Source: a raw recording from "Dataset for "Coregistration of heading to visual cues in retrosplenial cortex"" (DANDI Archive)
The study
The authors ask how mouse retrosplenial cortex aligns the sense of heading with visual landmarks. Awake mice are head-fixed under a two-photon microscope inside a round, air-floated chamber with visual cues on its wall, and calcium activity is imaged in local excitatory neurons or incoming axons.

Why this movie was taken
It is one of many recordings of axons from the anterodorsal thalamic nucleus, and was not chosen for what it shows. Female mouse SKKS093; GCaMP (GCaMP6s in the metadata) was delivered by virus in that nucleus; stray labelled cell bodies or dendrites may appear. A motor turns wall and floor around the mouse (first rotation block, lit according to the protocol). Heading relative to the chamber starts at 27 degrees and changes about 20 degrees per second; full turns end at 18.8, 37.8 and 56.2 s; cue positions were not recorded. Left: fluorescence, brighter when calcium rises. Right: dF/F against each pixel's 25th percentile, black -25.8% to white +303.4%, dim pixels damped. 150 frames, 0 to 59.6 s, each averaging 4 raw frames (0.4 s), timed at 10 raw frames/s as in the paper, though the file states about 20. Pixels 1.09 µm, central crop. Sideways motion corrected; focus shifts remain and can change the whole field suddenly.

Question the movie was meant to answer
Does calcium activity in these axons vary with heading as the chamber turns, and if so how?

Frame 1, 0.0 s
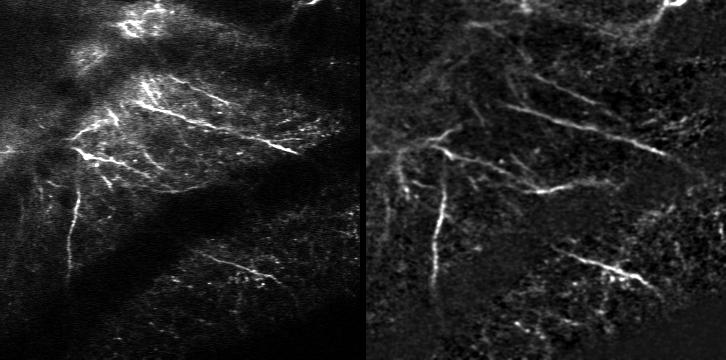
The anterodorsal thalamic nucleus supplies retrosplenial cortex with a heading signal. In other work, many of its neurons are head-direction cells, each firing most over a limited range of headings, kept current by vestibular input and anchored by visual landmarks. Spikes travelling down their axons open calcium channels, especially at boutons, and GCaMP6s reports that calcium with a decay of around a second, so at 20 degrees per second a response should trail its preferred heading and smear over tens of degrees. Because the motor turns the chamber around a fixed head, vestibular cues are missing; the test is whether vision and the moving floor can drive tuned activity that returns on each turn.

At 27 degrees, calcium is already well above baseline in a subset of processes: several long, smooth neurites, and a cluster of puncta beside the lower one that are probably boutons, stand out in dF/F, while much of the fine, speckled arbor stays near baseline. Signal along whole neurites suits spikes spreading through connected branches, but some of these thick processes may be stray dendrites, and a focus offset could mimic a rise. The dark diagonal band is probably a blood vessel's shadow. One frame cannot establish heading tuning.

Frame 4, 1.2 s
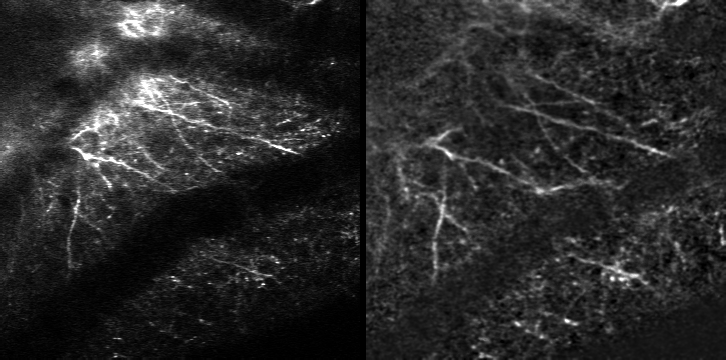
Different processes are now moving in opposite directions, as expected if separate neurons are being driven at different moments, but a small focus change could do the same. Over about 24 degrees of turn, calcium signal declines gradually in the long upper neurite and in the smooth neurite beyond the vessel shadow, at a pace compatible with GCaMP6s decay after firing slows. The puncta beside that lower neurite stay bright, which weakens the idea that they are its own boutons.

Between 0.8 and 1.2 s, a thin process crossing the long upper neurite stands out, together with what looks like a side branch. It appears along its visible length within one frame, which suits a spike burst invading a branched axon. The side branch of the descending neurite also strengthens. However, the bright structures at the top change outline over the same interval, so tissue moving in depth may have brought these processes into focus. Return at this heading on later turns would favour tuning.

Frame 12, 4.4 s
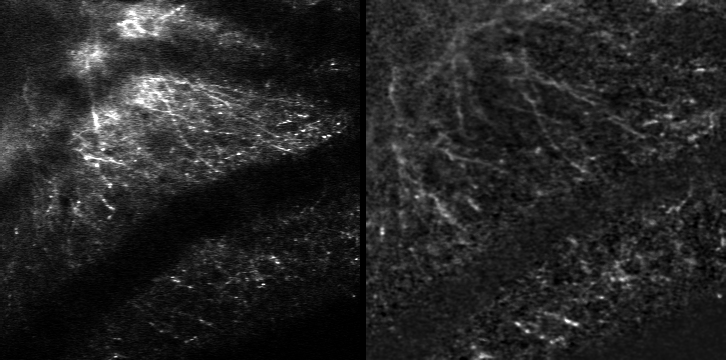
Over about 64 degrees of turn, the active set of processes is handed over piece by piece, as expected if axons with different preferred headings fire in succession. As the long upper neurite fades, a branched neurite above it lights up by 1.6 s, including a beaded, probably bouton-bearing branch, and weakens by 4.0 s. The thin process crossing the long neurite, first noted at 1.2 s, is strongest at 2.8 to 3.2 s, so its main response probably came later than that note implied.

Focus drift remains a serious rival. The neurite running from the left toward the vessel shadow loses its far stretch first and keeps its near end longest, which fits a tilted process leaving the imaging plane as well as uneven calcium clearance. By 4.4 s, new thin processes appear at the left just as most smooth neurites are lost. Some puncta beyond the vessel stay bright throughout, arguing against loss of focus everywhere. The next full turn must separate tuning from drift.

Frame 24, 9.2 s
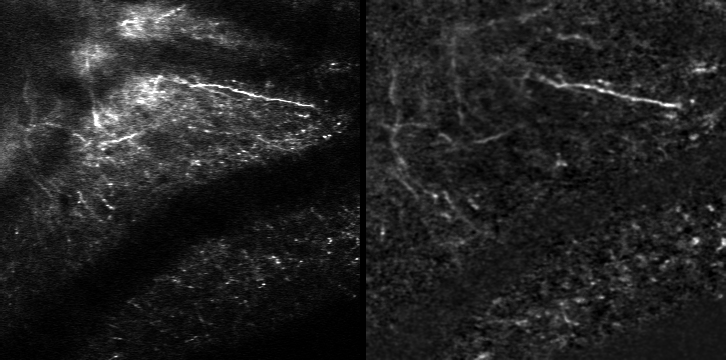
Calcium activity continues to pass between processes over about 90 degrees of turn. The clearest candidate for firing is a long upper neurite that lights along its visible length between 8.4 and 9.2 s while nearby puncta and the surrounding arbor change little, as a spike burst spreading through one process would produce. It follows the course of the branched, beaded neurite lit from 1.6 to about 3.2 s, not that of the long neurite active at the start, whose far end lies some 50 µm away. If it is the same process, it has responded from about 55 degrees and again from about 190, which a single narrow tuning peak would not explain.

Other changes look less selective. By 6.0 s a straight neurite and several oblique processes at the lower left appear together, then fade over about 3 s. Meanwhile, vertical processes on the left that were visible at 4.4 s disappear, then return by 8.4 to 9.2 s, well before a full turn. Such a grouped exchange could reflect tissue moving in depth. Yet fine puncta and a dark oval gap among the oblique neurites hold their places, so repeated firing, perhaps in stray dendrites, is at least as likely.

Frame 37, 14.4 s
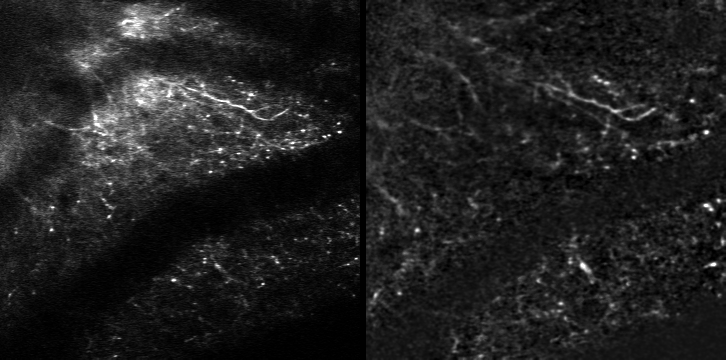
Calcium activity passes from one long neurite to another over roughly 100 degrees of turn. The straight upper neurite stays strong to 10.0 s, dims along its length by 10.8 s and is nearly lost by 12.8 s, a fall with a time constant near 1.5 s that GCaMP6s decay would give once firing stops. Puncta just above it persist, so they are probably boutons of another axon.

By 12.8 s a differently shaped neurite has appeared just below, with a kinked far end and a beaded descending branch. It strengthens to 14.4 s, when a fork shows near its end, as expected if spikes invade connected branches. Puncta along the vessel edge and a compact bright spot beyond the vessel emerge over the same seconds, while the vertical process and oblique neurites on the left fade and new thin ones replace them. So broad an exchange suits many axons or stray dendrites changing their firing; tissue moving in depth could add to it, but the arbor's fine speckle changes no more now than at other times. The first turn is still incomplete, so tuning remains untested.

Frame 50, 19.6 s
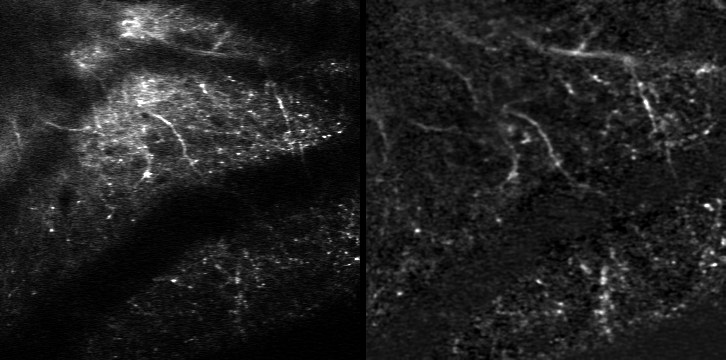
Calcium activity passes to a new set of processes as the first full turn closes. The kinked neurite stays strong until about 16.0 s, dims along its length by 16.8 s and is lost by 18.0 s, as expected if its firing stopped and GCaMP6s signal decayed. Puncta on its beaded descending branch outlast it, so contrary to the last note, that branch may belong to another axon.

From 18.4 s a beaded column brightens beyond the vessel, and between 18.8 and 19.6 s a thick, branched upper neurite, an apparently continuous beaded descending process and two curved neurites appear together. Neighbouring puncta barely change, which favours bursts in a few neurons over a depth shift. Such synchrony suggests shared drive or branches of one cell.

The heading is now near 43 degrees, just past the starting point. The movie opened at 27 degrees, yet none of these smooth processes was lit as the chamber first passed this heading. The branched neurite of 1.6 s took a different course some 40 µm away, so it is not an earlier appearance of the thick one. The first completed turn therefore shows no clear return.

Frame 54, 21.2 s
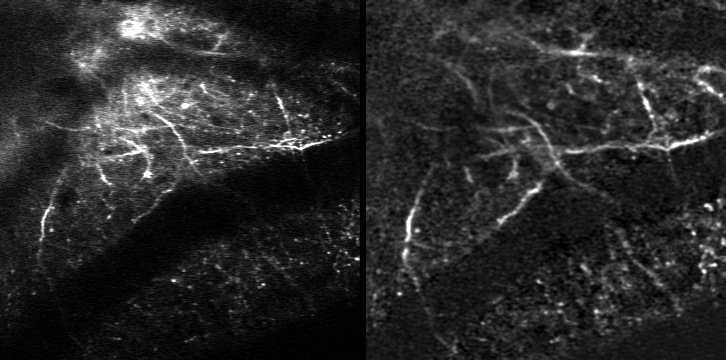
A new group of processes joins those already active, which suits a strong burst in one or more branching neurons. A long neurite beside the vessel is barely detectable at 20.4 s, clear at 20.8 s and strong at 21.2 s. An oblique process at the vessel edge and a descending neurite at the lower left rise almost in step with it, so they could be branches of one cell, though no junction proves it. Spikes would cross these lengths within milliseconds, so the 0.8 s rise probably reflects calcium building up with repeated firing.

The branched upper neurite, beaded descending process and central curved neurite largely persist, and the fine puncta and dark oval gap at the lower left stay in place, arguing against a wholesale change of plane. A forked, beaded process strengthens at the far edge beyond the vessel. The beaded column there and thin processes at the far left fade while fine neurites emerge elsewhere, which staggered firing or a small depth shift could produce. Heading is near 74 degrees; no clear first-turn match is established.

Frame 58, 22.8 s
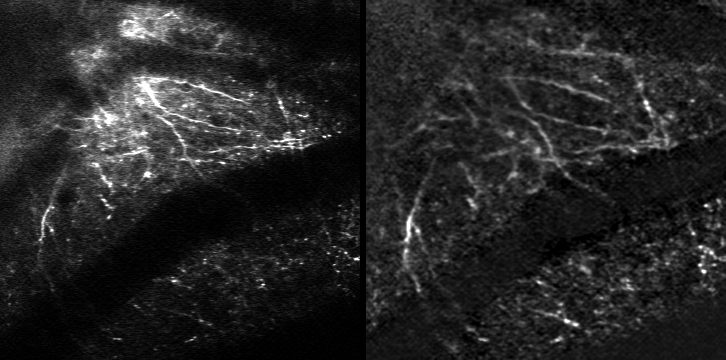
Activity is handed on again as the heading reaches about 105 degrees, with one group of processes fading while another appears. The long neurite beside the vessel and the oblique process at the vessel edge weaken from 22.0 s, as GCaMP6s signal would after firing slows, and the branched upper neurite dims with them. The lower-left descending neurite stays strong for longer, which slightly weakens the idea from 21.2 s that it shares a cell with those two, although calcium may simply clear more slowly from a thicker process.

Meanwhile two long, roughly parallel processes emerge between the upper neurite and the vessel, faint at 22.0 s and clear by 22.8 s. They and the central curved neurite seem to converge toward one bright spot, so they may be branches of one cell.

Tissue moving in depth is a fair rival beyond the vessel, where the fine speckle changes more than usual, and the vessel-side neurite loses its far stretch first. Puncta and the dark oval gap at the lower left hold their places, however. At the matching first-turn heading, near 4 s, most smooth neurites were fading, so repeatable tuning is still unproven.

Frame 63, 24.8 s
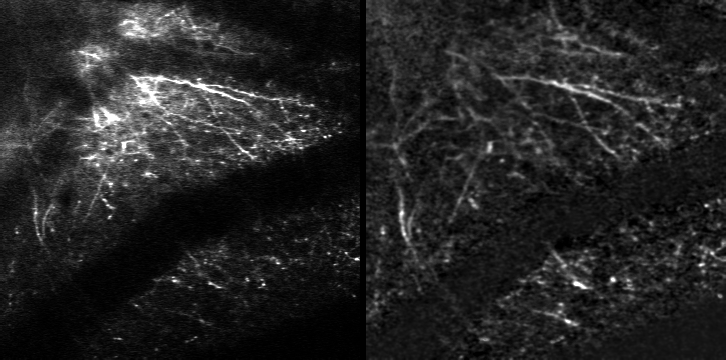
Activity passes to neighbouring processes as the heading goes from about 105 to 141 degrees, and one of them is a familiar one. A long neurite beside the upper of the two parallel processes appears at 23.6 s and is strong along its length by 24.0 s. It follows the course of the neurite that lit at 1.6 s and again at 8.8 s, so this process has now begun to respond near 55, 190 and 120 degrees, which argues against a single narrow heading peak. An oblique process below it rises at 24.4 s. The central curved neurite and lower parallel process fade over 1 to 2 s, compatible with GCaMP6s decay, while the upper one stays bright. That divergence weakens the 22.8 s idea that all three belong to one cell.

At the lower left the descending neurite gives way to a differently shaped pair, and the bead cluster far beyond the vessel fades as other processes there emerge; new firing or a small depth change would both fit. The matching first-turn heading falls near 6 s, when a straight neurite and lower-left oblique processes were noted. A slanting lower-left process appears by 24.0 s, but on a different course, so it is not a return.

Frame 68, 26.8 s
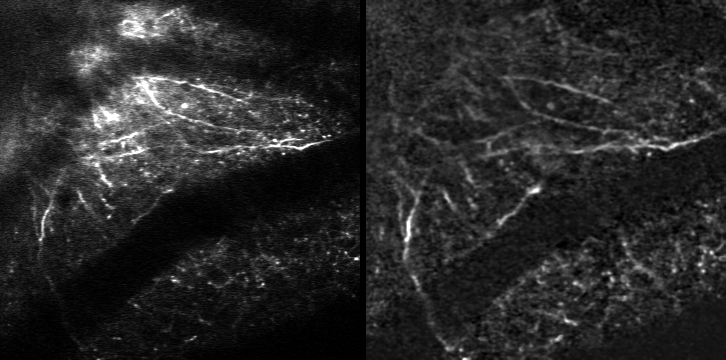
Activity passes to another set of processes as heading goes from about 141 to 178 degrees, and this set has been seen before. The oblique process and the long neurite beside the upper one fade between 25.2 and 26.0 s, compatible with GCaMP6s decay, while the upper one lasts longer. By 26.8 s the neurite along the vessel edge, the process ending in a swelling beside it and the lower-left descending process have lit again along the courses they took at 20.8 to 21.2 s. They rise almost together both times, which revives the idea, weakened at 22.8 s, that they are branches of one cell or share their drive.

The vessel-edge neurite first shows at its far end at 25.6 s, then along progressively more of its length until 26.8 s. Spikes would cross it in milliseconds, so this slow spread suits uneven calcium build-up, or a tilted process coming into focus. Oblique bright structures beyond the vessel weaken.

The two onsets fall near 67 and 173 degrees, less than 6 s apart, so one narrow heading peak would not explain them. At the matching first-turn heading, near 8 s, none of the three was evident.

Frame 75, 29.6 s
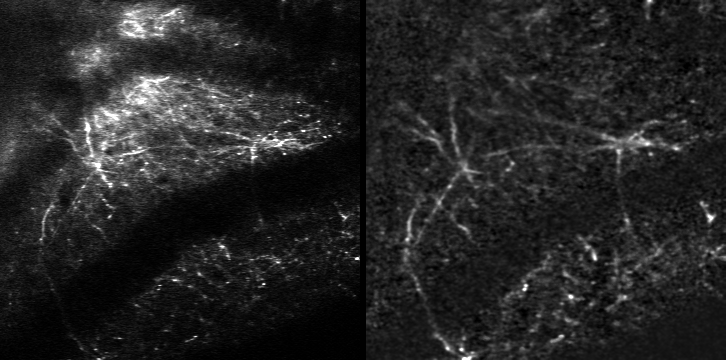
Two groups of processes, each converging on its own point, now dominate, as calcium events invading two branched structures would produce. The lower-left neurite peaks near 27.2 s. Between 28.0 and 28.8 s, arms meet at a hub on the left, apparently joined to that neurite, while a second cluster forms at the vessel edge and sends a thin process across the vessel shadow. Both persist to 29.6 s. Such radiating arms look more like dendritic branch points, perhaps the apical tufts of stray labelled cortical neurons, than thalamic axon arbors. In layer 5 cells of visual cortex, calcium transients commonly spread through the whole tuft [PMC6974354]. So the earlier habit of treating smooth neurites as likely axons now looks less safe. A small depth change could still help to reveal the hubs, but the surrounding speckle changes no more than usual.

The process ending in a swelling and the upper parallel processes fade first, largely by 28.8 s. The vessel-edge neurite stays strong to 28.0 s, then dims over more than a second, compatible with GCaMP6s decay.

Heading goes from about 178 to 232 degrees. Near 10.8 s, the first-turn match, no comparable hubs were noted, so repeatable tuning remains unsupported.

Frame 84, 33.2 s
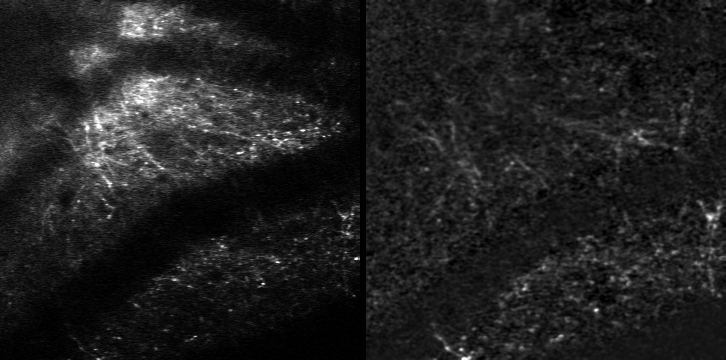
Calcium activity subsides across most of the smooth processes as heading goes from about 232 to 300 degrees, after a brief final recruitment. By 30.4 s an oblique process appears toward the vessel, and by 30.8 s a short branched one strengthens beside it, together with a broader stretch leading into the vessel-edge cluster. The oblique and short processes weaken by 32.0 s, fast enough for a burst followed by GCaMP6s decay. The left hub and vessel-edge cluster dim together over about 2 s, as if drive to both fell. The long lower-left neurite loses its middle while bright spots near its far end remain; they may be boutons of another axon, so this pattern need not mean a change of depth.

The arbor's puncta remain visible, and a forked process beyond the vessel stays bright and gains a descending arm by 33.2 s, so focus is not lost everywhere.

The first-turn match, near 14.3 s, had a strong kinked neurite with a forked end. No comparable one is evident now, which argues against simple repeatable tuning in that process.

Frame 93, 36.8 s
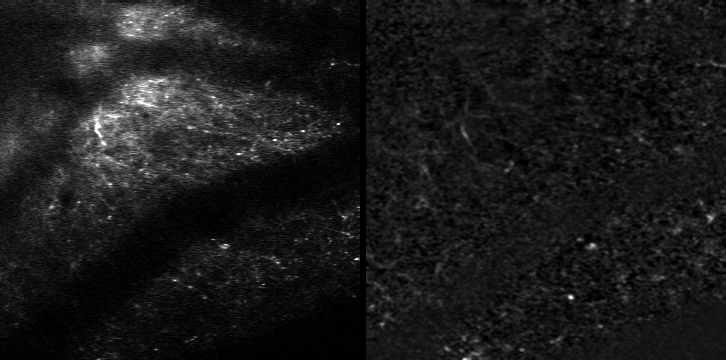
Activity across the arbor drops to its quietest level so far as heading goes from about 300 to 8 degrees, after a few brief recruitments. Beyond the vessel, an oblique beaded process rises at 33.6 s, stays clear at 34.4 s and fades by 36.0 s, as a short burst followed by GCaMP6s decay would. A long thin neurite on the near side of the vessel is clear at 34.4 s and gone by 35.2 s, which suits either a brief response or a momentary depth shift.

The speckled arbor beyond the vessel dims over the same seconds, so many axons may be firing less, or the tissue may have moved. Two compact puncta there stay bright from 35.2 s, possibly boutons still active. By 36.8 s a short vertical process on the left and a beaded one far above the vessel appear together.

The first-turn match, near 17.8 s, followed the kinked neurite's decline; no comparable decline is visible now. The branched upper neurite's possible return, due near 38.6 s, is the next test.

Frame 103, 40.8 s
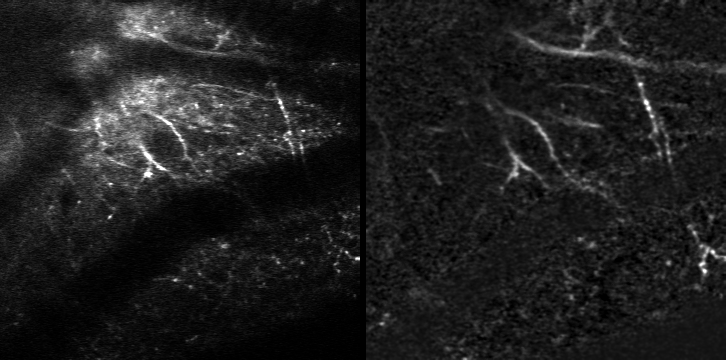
A set of processes matching the one described at 19.6 s returns almost exactly one turn later, the strongest support so far for heading-locked signal. As heading goes from about 10 to 90 degrees, a curved neurite and parts of a beaded process are faint at 37.6 s; by 38.0 s the thick branched upper neurite joins them. Half of each rise is reached near 30 to 40 degrees on both turns. All three largely persist to 40.8 s, longer than GCaMP6s decay from one brief burst. A forked, beaded process at the far edge beyond the vessel returns too, on the course it took at 21.2 s.

Repetition alone does not prove tuning. The same set stayed dark when the movie began at 27 degrees, so it does not return on every turn, and the near-simultaneous onset suits branches of one cell or shared drive. A chamber tilting once per turn could refocus the same tissue, but the fine speckle shows no matching once-per-turn cycle.

A short neurite between the curved and beaded ones is clear at 38.8 s, lost by 40.0 s and back by 40.8 s, when the Y-shaped process's lower arm also strengthens. The lower arm matches the short process of 30.8 s, so another cell is probably firing repeatedly among the returning set. Thick, radiating branches may still be stray dendrites; the beaded processes are better axon candidates.

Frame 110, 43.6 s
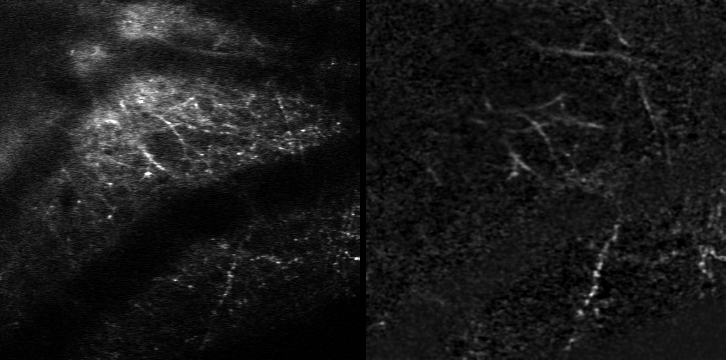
The returning group now switches off as heading goes from about 90 to 144 degrees, while a beaded process, perhaps an axon, lights beyond the vessel. The beaded descending process stays strong to 41.6 s, then fades with a time constant near 2 s, as GCaMP6s would after firing slows. The branched upper neurite and curved neurite weaken with it, reaching half strength near 130 to 135 degrees, against 105 to 125 on the second turn. That rough match lends some support to heading-locked signal, though the group stayed dark throughout the first turn.

From 41.6 s a chain of puncta strengthens beyond the vessel and is clear along its length by 43.6 s; the regular beads suggest boutons. It roughly lines up with the end of the curved neurite, but their opposite changes argue against one cell unless depth is shifting. No comparable chain was noted at the second-turn match, near 25 s. The central short neurite, clear at 38.8 s, is strong again from 41.6 s and persists to 43.2 s, so it is not following the group's single rise and fall.

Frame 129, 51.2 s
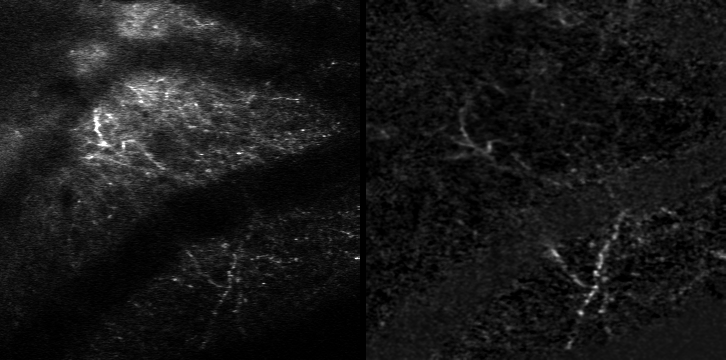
The beaded chain beyond the vessel stays active while the heading goes from about 144 to 292 degrees, too long for one brief burst. Including its rise from 41.6 s, its signal spans well over 150 degrees, broader than a single narrow tuning peak blurred by GCaMP6s. Sustained firing would explain this. By 50.0 s a second beaded strand runs beside it, on the course of the beaded column seen near 19 s. That column rose near 25 degrees and this strand near 255, so it is not tied to one heading. By 51.2 s a smoother process meets the chain from the side; contact does not prove a shared cell.

Across the vessel, the remaining smooth processes fade to near silence by 46.0 s. At 48.8 s an oblique neurite toward the vessel and a short thick one beside it appear together, then weaken. They match the pair lit at 30.8 s, near the same heading, but also at 38.8 and 41 to 43 s, near 50 and 90 to 135 degrees, so one cell firing repeatedly is a better reading than a heading response. By 51.2 s a curved process on the left ends in radiating branches, which fits a dendrite better than an axon. A small depth change near 50 s may add to these exchanges.

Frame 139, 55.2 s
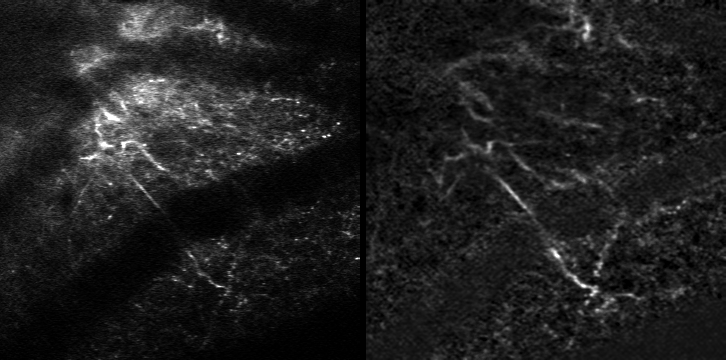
Two long processes, both heading from the radiating hub on the left across the vessel, light in turn as heading goes from about 292 to 8 degrees. The first, strong by 52.0 s, runs to the top of the beaded chain and is nearly gone by 53.2 s. The second starts near the hub at 52.4 s, extends to the chain's lower part by 53.2 s, is brightest around 54.0 to 54.4 s and weakens by 55.2 s.

The apparent link between hub and chain weakens the 43.6 s argument against one cell, and the beads may be dendritic spines or varicosities rather than boutons. The chain was bright before the link appeared. A calcium event spreading in stages through one branched cell, separate bursts in overlapping processes, or a change of depth exposing the connection could each produce this order, and the movie does not separate them.

The chain's lower stretch fades while hub branches strengthen, and the short oblique and thick pair flares again by 54.4 s. At the second-turn match, near 36.8 s, the arbor was at its quietest, so this activity is not simply heading-locked.

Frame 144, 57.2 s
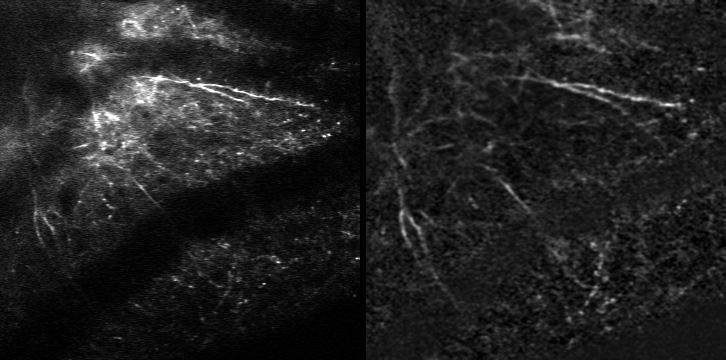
A forked upper neurite switches on along its whole visible length between 56.8 and 57.2 s, with heading near 47 degrees. It is not the thick branched neurite of 19.6 and 38.0 s, which runs some 40 µm away and stays dark, as do its curved and beaded partners. That set has therefore failed to return on this pass through its heading, as it also failed to show at the start.

The upper arm of the fork instead follows the neurite lit at 1.6, 8.8 and 24.0 s, and the lower arm follows the upper near-parallel process of 22.8 s. The upper arm's strong onsets now fall near 55, 190, 120 and 45 degrees. The first and last are close, but the middle two are not, so it is not tuned to one narrow heading.

A spike burst could light connected branches this quickly. A long vertical process on the left, faint from about 56.0 s, sharpens and shows its split branches in the same step; it also accompanied the upper arm near 9 and 24.8 s, so the two may share drive. The fine speckle at the lower left shifts more than usual, and a kinked process present there from 56.0 s disappears, so a small depth change probably contributes too. The hub and its link to the chain fade over the 2 s, compatible with calcium clearance.

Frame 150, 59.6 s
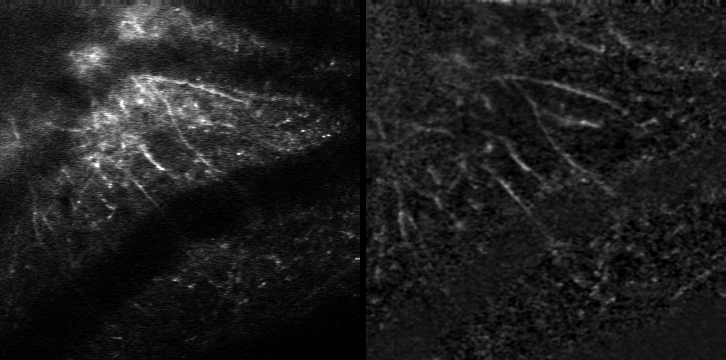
The two arms of the forked upper neurite part ways as heading goes from about 47 to 93 degrees. The upper arm dims from 58.0 s, its far stretch first, while the lower arm is strong along a longer, curved course by 58.0 to 58.4 s and then retreats toward the fork by 59.6 s. Spikes in a single cell would normally invade both arms. The lower one also outlasted the upper at 25 to 27 s, so these are probably two neighbouring processes.

Between 58.8 and 59.2 s a long curved neurite, a short process beside it and oblique neurites near the vessel emerge together, while the left split process fades. The curved neurite follows the thin process of 2.8 s and the oblique one of 30.4 s, not the curved partner of the 38.0 s set. Its appearances fall near 80, 245 and 85 degrees, so it shares a heading with only one of them, and it was absent at this heading on the two turns between. The short process and one oblique neurite are the pair that flared at 48.8 and 54.4 s.

The 19.6 and 38.0 s set is still dark, well past its heading. Across three turns calcium signal varied strongly, yet no followed process returned at one heading on every turn, so heading tuning is not established.

